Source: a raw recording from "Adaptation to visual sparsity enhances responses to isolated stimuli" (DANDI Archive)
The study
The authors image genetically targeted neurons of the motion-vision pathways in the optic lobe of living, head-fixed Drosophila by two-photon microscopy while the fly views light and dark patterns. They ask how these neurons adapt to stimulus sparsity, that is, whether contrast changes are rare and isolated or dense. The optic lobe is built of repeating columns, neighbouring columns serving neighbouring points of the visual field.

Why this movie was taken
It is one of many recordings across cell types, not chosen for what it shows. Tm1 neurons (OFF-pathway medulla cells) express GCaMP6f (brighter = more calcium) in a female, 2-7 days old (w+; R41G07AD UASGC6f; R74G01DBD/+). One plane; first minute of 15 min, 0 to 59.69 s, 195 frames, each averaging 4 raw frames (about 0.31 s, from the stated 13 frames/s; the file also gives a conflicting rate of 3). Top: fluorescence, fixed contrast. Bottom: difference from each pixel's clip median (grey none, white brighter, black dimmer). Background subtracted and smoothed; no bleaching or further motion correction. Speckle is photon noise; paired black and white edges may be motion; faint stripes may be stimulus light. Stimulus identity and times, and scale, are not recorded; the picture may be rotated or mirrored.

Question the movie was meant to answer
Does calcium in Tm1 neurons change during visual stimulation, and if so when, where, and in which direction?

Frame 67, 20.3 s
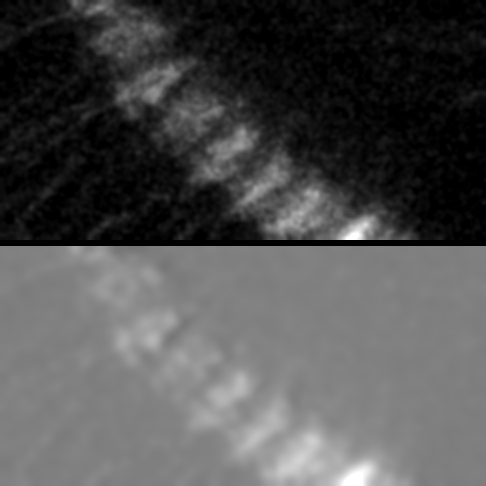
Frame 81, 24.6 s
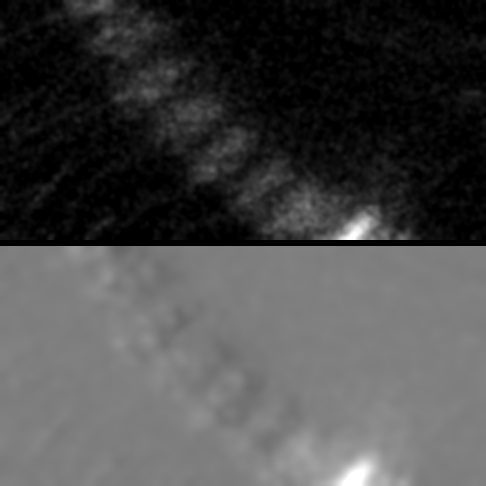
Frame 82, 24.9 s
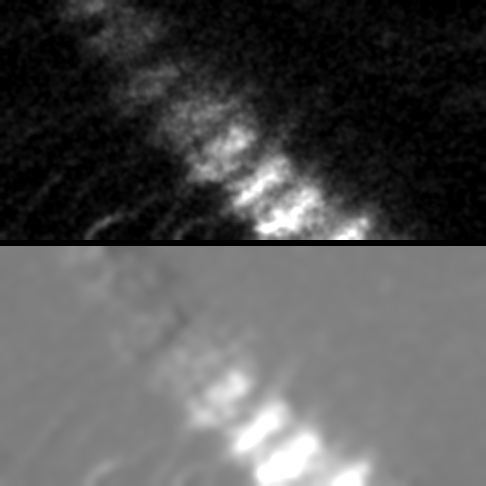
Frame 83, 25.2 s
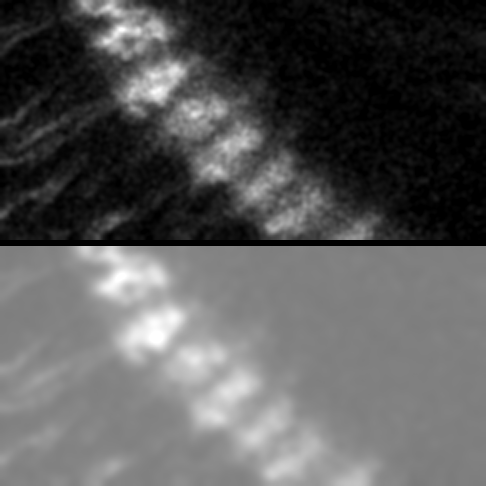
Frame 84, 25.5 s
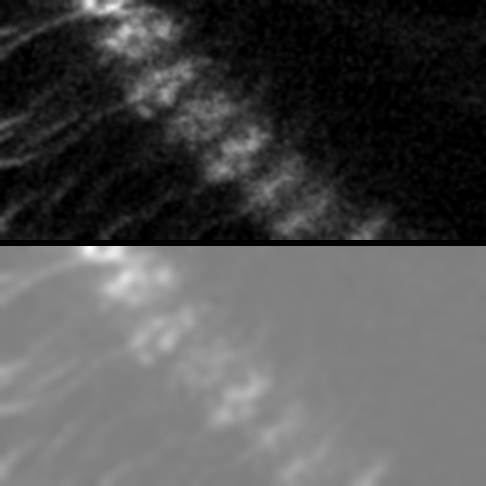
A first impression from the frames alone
One column answers a second time, about 1.5 s after the forward front has passed it. The notes treat the lone fourth-arbor rises as separate local events, but put together they follow the forward sweeps. The fourth arbor is recruited at about 20.0, 32.3 and 44.3 s, and rises again, largely alone, at 21.2-22.2, 33.8 and 45.8 s. The notes add 58.2-58.8 s after the sweep that began at 56.6 s. That is four of five forward sweeps, at a similar lag and far longer than the 0.6-0.9 s crossing. No such repeat is evident after the reverse sweeps (26.5 and 51.1 s are near rest), nor clearly after the first weak sweep near 8 s. A trailing bar edge should give every column a second response, so the restriction to one column is unexplained. It could be a fixed visual feature seen by that column, a delayed or rebound input after one direction of motion, or chance among many local events. At 33.2 s the arbor is already raised, so the lag is not exact.

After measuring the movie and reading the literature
One column re-brightens, but timing may be chance
In one fly, one column of visual cells brightened again after four of five activity sweeps in one direction and after none of four in the other, but a search as broad as ours would turn up so strong a difference by chance about 38% of the time, and no column in the one comparable fly did the same.

First, what counts against it. When both flies, eight columns each, five lags and either direction are searched together, a forward-reverse difference as large as this one arises by chance with P=0.38. The one comparable fly shows no such column in eight. The full recording, the stimulus log and retinal position cannot be examined here. So the link to forward sweeps is not established.

What is seen is solid. Tm1 cells report darkening from one point of the visual field each, and activity crosses the row of arbors one way at about 7.7, 20.0, 32.3, 44.3 and 56.6 s and the other way at about 13.0, 25.2, 37.5 and 49.5 s. The fourth arbor brightens again after four of the five forward sweeps, by 0.89, 0.50, 2.41 and 0.60 dF/F, 8 to 31 noise units above its neighbours, with or without registration and with shifted regions. The same patch lights each time (r 0.85-0.97) and the process leaving it brightens too. It does not do so after the four reverse sweeps. Averaging, background subtraction and smoothing could not make one arbor and its process brighten alone.

The pattern is less tidy than first described. The first forward sweep gives almost nothing (z 2.4). After 44.3 s many arbors become active. The arbor had not fully settled before three of the four late rises. Moving the window start to 1.5 s leaves three hits, to 1.8 s one. It also rises at 52.6 s with its neighbours, late after a reverse sweep.

Taken alone, this arbor's timing has P about 0.03-0.04, and all four of its solitary episodes share one phase of a 12-s cycle (uncorrected P 0.002). That keeps a real lock possible, but it was chosen after looking.

The second fly has nearly the same response schedule, so the stimulus was probably the same; none of its arbors exceeds two of five forward hits, though three are noisy. A trailing edge should strike every column. A symmetric reflection should precede reverse sweeps, and does not clearly do so. Rebound is neither shown nor excluded by five sweeps.

Chance alignment of local visual events is the leading account (about 40%), closely followed by a local contrast seen at a fixed phase of the cycle (about 38%), perhaps through retinal drift, known from other fly work (PMC10103069). Both causes are inference. The source paper was not available; its record does not mention it.

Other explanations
(a) Delayed or rebound input intrinsic to the column, direction-dependent, about 10%. For: 4 of 5 forward, 0 of 4 reverse. Against: late/direct ratio 0.2-2.1, and rho 0.6, P 0.28, n=5, which cannot exclude scaling; no counterpart in neighbours or the other fly.
(b) Second field location or reflection of the moving bar, about 7%. Predicts a rise 1.2-2.2 s before reverse sweeps; median 0.03 solo. A4 was high before the 49.5 s sweep (0.8 to 0.1), but in a period of general activity. Asymmetric geometry is not excluded.
(c) Trailing edge of a wide bar, about 3%. Should hit all columns.
(d) Tissue motion, focus change or neighbour leakage, about 2%. Against: checks. One plane, so z movement is not measured directly; at 33.8 s the neighbours stay at rest (A3 -0.09, A5 -0.10).

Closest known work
Nearest opened: PMC10103069 (passages): fly retinas smoothly track motion, receptive fields shift with the retina, and small saccades activate visual neurons. Same: a possible direction-dependent route to exciting one column. Differs: LC14 electrophysiology and retinal tracking, no Tm1. Left as new: only the one-column, 4-of-5 coincidence, which is not secure.
PMC8371135 (passages): Tm1 responds to dark bars in a confined region and not to bright bars. Same cell and indicator; flashed bars; no delayed second response in the passages read.
PMC6823504 (passages): two-photon Mi1 imaging at about 13 Hz with a panoramic screen; methods only.
PMC6917495 (search opening only): T5 fast depolarisation and persistent offset hyperpolarisation; different cell and sign.

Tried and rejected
Tests the claim needs: (1) excess over chance allowing for the search: run, came out against (P 0.38); (2) repeat in another fly: run in one, 0 of 8 arbors; (3) full 15 min and stimulus log: cannot be run; (4) retinal tracking: cannot be run. Rejected: motion, ROI and smoothing, repeated frames, leakage, symmetric reflection, a feature common to all columns. The processing: averaging four raw frames (0.31 s) blurs lags but cannot create one-column rises; subtracting one background value per frame cannot either; the display's median difference was not used for traces; 8-bit saturation is under 1% of pixels and falls at sweeps. The excerpt matters: one minute of 15 gives only five sweeps, which could produce an apparent lock by selection. The record was read alongside the first pixel calls; the windows had been set by the first reader.

